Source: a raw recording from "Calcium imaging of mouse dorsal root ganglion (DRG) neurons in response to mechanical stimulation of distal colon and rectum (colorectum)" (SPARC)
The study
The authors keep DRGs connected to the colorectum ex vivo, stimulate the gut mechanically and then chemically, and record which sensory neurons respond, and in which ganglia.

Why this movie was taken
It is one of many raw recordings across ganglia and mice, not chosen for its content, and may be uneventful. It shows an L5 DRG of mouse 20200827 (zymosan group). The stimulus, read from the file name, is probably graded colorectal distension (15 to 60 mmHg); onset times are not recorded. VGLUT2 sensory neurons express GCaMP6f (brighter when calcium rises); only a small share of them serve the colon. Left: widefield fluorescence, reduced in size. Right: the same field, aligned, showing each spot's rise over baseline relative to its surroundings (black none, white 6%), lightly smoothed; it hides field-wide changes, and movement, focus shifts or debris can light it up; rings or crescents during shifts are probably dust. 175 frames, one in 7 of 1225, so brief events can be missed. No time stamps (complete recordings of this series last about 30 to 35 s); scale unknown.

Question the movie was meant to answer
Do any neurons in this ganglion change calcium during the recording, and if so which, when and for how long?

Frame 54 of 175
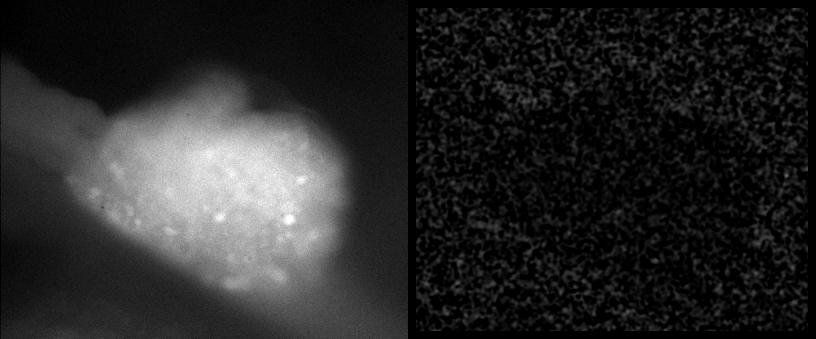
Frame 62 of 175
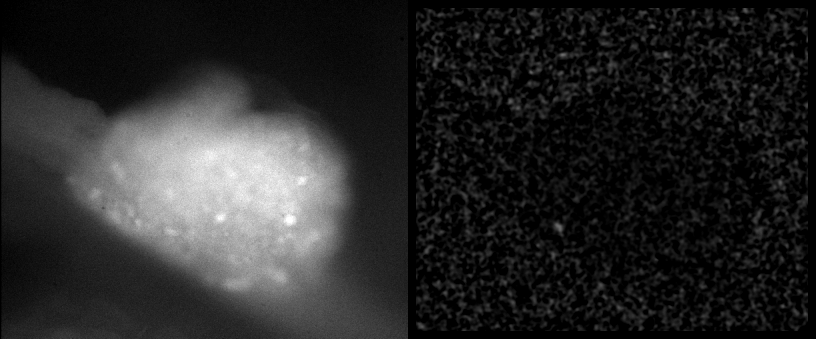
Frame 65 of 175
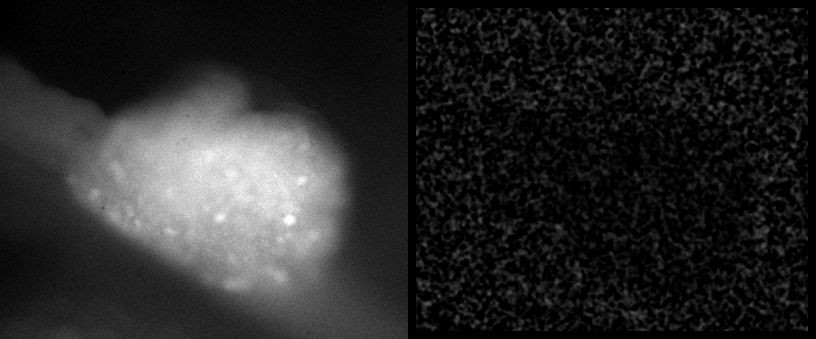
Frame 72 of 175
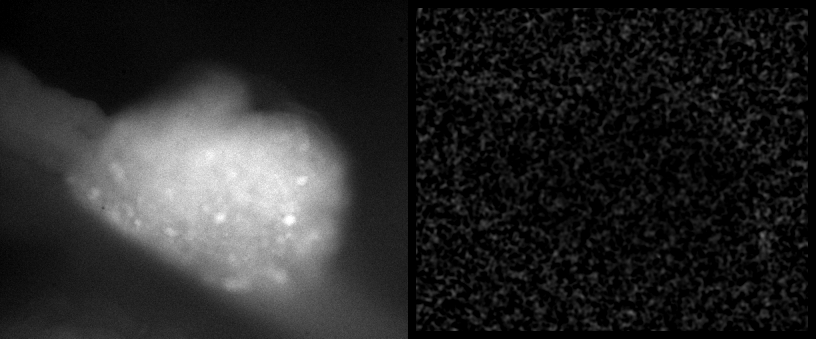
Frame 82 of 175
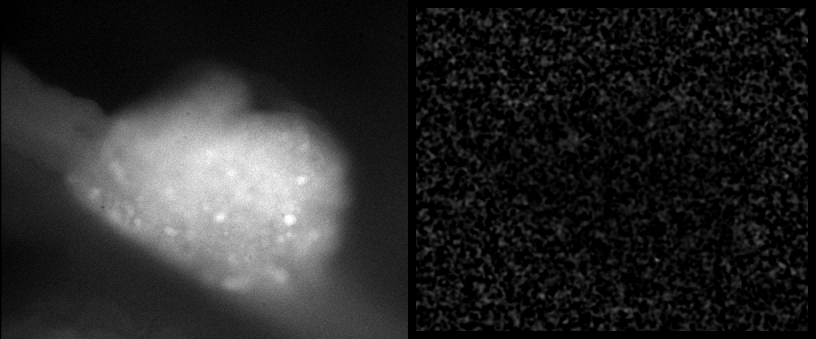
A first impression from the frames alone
One small neuron, not visible as a separate soma at rest, shows repeated brief calcium rises at one fixed place. Seen: a compact soma-sized spot returns at the same position (clear on the sheets at frames 62, 102, 105 and 125), measured in the notes at about 2 to 4% with fast onset and slower decay. The sheets add an internal control. Sharp dust specks, which light up when the field shifts, are strong at frames 107 to 120 while this site is dark, and they are absent or weak at 62, 102 and 105 while the site is bright. The two signals therefore dissociate in both directions, which argues against displacement. Known: GCaMP6f in DRG somata resolves few-spike events that clear within about one to two seconds. Inference: this is one VGLUT2 neuron firing a few action potentials per bout; whether it serves the colon is unknown.

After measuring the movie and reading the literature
One faint nerve cell flickers during gut stretching
One fixed, cell-sized spot in a mouse sensory ganglion brightened briefly about ten times in the middle of one recording, most likely a single nerve cell firing, but the telltale shape of the flashes could not be confirmed and nothing shows that gut stretching drove it.

What could not be shown comes first. A GCaMP-like fast rise and slower fall was not confirmed: of ten peaks, six fall more slowly than they rise (p = 0.38), and the full-rate trace is unavailable. The site does not repeat in the one other recording of this ganglion, although focus probably differs there.

What is seen is one dim, cell-sized spot on the lower flank of this L5 ganglion that brightens repeatedly by about 2 to 4%. Ten short bouts occupy 15 of 90 frames between 41 and 130, and 0 of 85 outside. None of 103 control sites with similar brightness and edge gradient exceeds two such frames. The spot is present in raw, unaligned fluorescence, so the processed panel did not create it. Keeping one frame in seven may still distort event shape and number.

Movement is the main rival, because the tissue jitters mainly in the same window. Shifts and dust displacement each explain about 5% of the trace. Seven of 15 event frames fall on motion steps, no more than expected from 34 of 90 (p = 0.31), and without those frames 8 of 56 inside remain against 0 of 82 outside. A dip at frame 76 follows a shift, and dust is also displaced during the last bright bout, so the first reader's dust control is only partial.

The simplest explanation, inferred, is one VGLUT2 neuron firing briefly (about 0.82). The same laboratory matched transients of about 3% to single spikes (PMC6513768). Against it, only one or two of these events meet the laboratory's own criterion of a 3% rise within 200 ms, and they look shorter than its 1.31 s average. Spike number is untested.

Whether it serves the colon is also untested. Tissue steps suggest four equal plateaus, at about frames 8-32, 41-64, 74-97 and 106-129, the last two clearly matched in another mouse's distension recording. The cell is silent in the first and fires in the other three, as a higher-threshold afferent might. But it fires as much in pauses (4 of 17 frames) as in plateaus 2-4 (11 of 72), is not graded, and is not significantly locked (p = 0.08 to 0.11). Irregular ongoing or movement-related firing is at least as likely.

Such transients are what the source method was built to record, and ongoing DRG activity in inflammation is known. What is new is one more example, from one zymosan-group mouse. The full-rate trace and the valve log would settle event shape and stimulus locking.

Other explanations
1. Displacement or dust (about 0.12). For: a speck lies about 11 px away, jitter and events share a window, 7 of 15 events are on motion steps. Against: not enriched, 8 events on other frames, 0 of 103 controls, compact blob.
2. Focus change (about 0.04). Against: no plateau-long offset, and matched neighbours stay flat.
3. Debris or non-neuronal cell (about 0.02). Against: ten returns to one place.

Within the neuron reading:
(a) Distension-responsive with threshold above 15 mmHg (about 0.3). Movement steps suggest four plateaus at about frames 8-32, 41-64, 74-97 and 106-129, best seen in Lyr2; the last two match clearly in the movie named 'distend1', the second only roughly. Events: 0 of 24, 5 of 24, 2 of 24, 4 of 24 frames, 0 of 46 after. Against: not graded; pauses as active (4 of 17) as plateaus 2-4 (11 of 72); circular-shift p = 0.11 (plateaus) and 0.08 (whole window); no repeat in Lyr2. Onsets and pressures are inferred.
(b) Irregular ongoing or movement-related firing (about 0.5). For: pause firing. Against: silence in all 85 frames outside the window. The cause of firing is untested.

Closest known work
PMC6513768 (opened, passages; nearest): same preparation and indicator; transients matched to single spikes by intracellular recording; few spikes at threshold; 7 of 791 colorectal afferents in L5, all high-threshold muscular. Differs: those were stimulus-classified; ours is not shown to be stimulus-locked. Left as new: one more example, from a zymosan-group mouse.
PMC7991386 (opened, passages): source method, same event class.
PMC11017743 (opened, passages): ongoing transients in L4 DRG neurons in inflammatory models, in vivo, GCaMP6s, lidocaine control. Differs in organ, indicator and control.
Other hits were seen only as search openings.

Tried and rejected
Lyr1 and Lyr2 as simultaneous planes: not supported (no high-frequency brightness correlation; same dust pixels), so probably successive trials (inference). Centroid dust tracking was too noisy; template fitting agreed across four specks in the main movie (y correlation 0.71-0.92) but failed in Lyr2 and L1. The binary 'all bouts in the window by chance' value of 0.001 was dropped because bouts are not independent and the window was chosen after seeing the data. My earlier statement that three plateaus match in 'distend1' is narrowed to two. The claim of slower decay was tested and not upheld.
Processing: the right panel is smoothed in time and space and cannot alone show event shape. The site persists in the left panel with no alignment (15 frames above 1.6%, r = 0.98 with the aligned trace), so the panel and the alignment did not create it. Keeping one frame in 7 can miss events and distort their shape, count and duration. Whether the deposited file was itself stabilised is unknown.

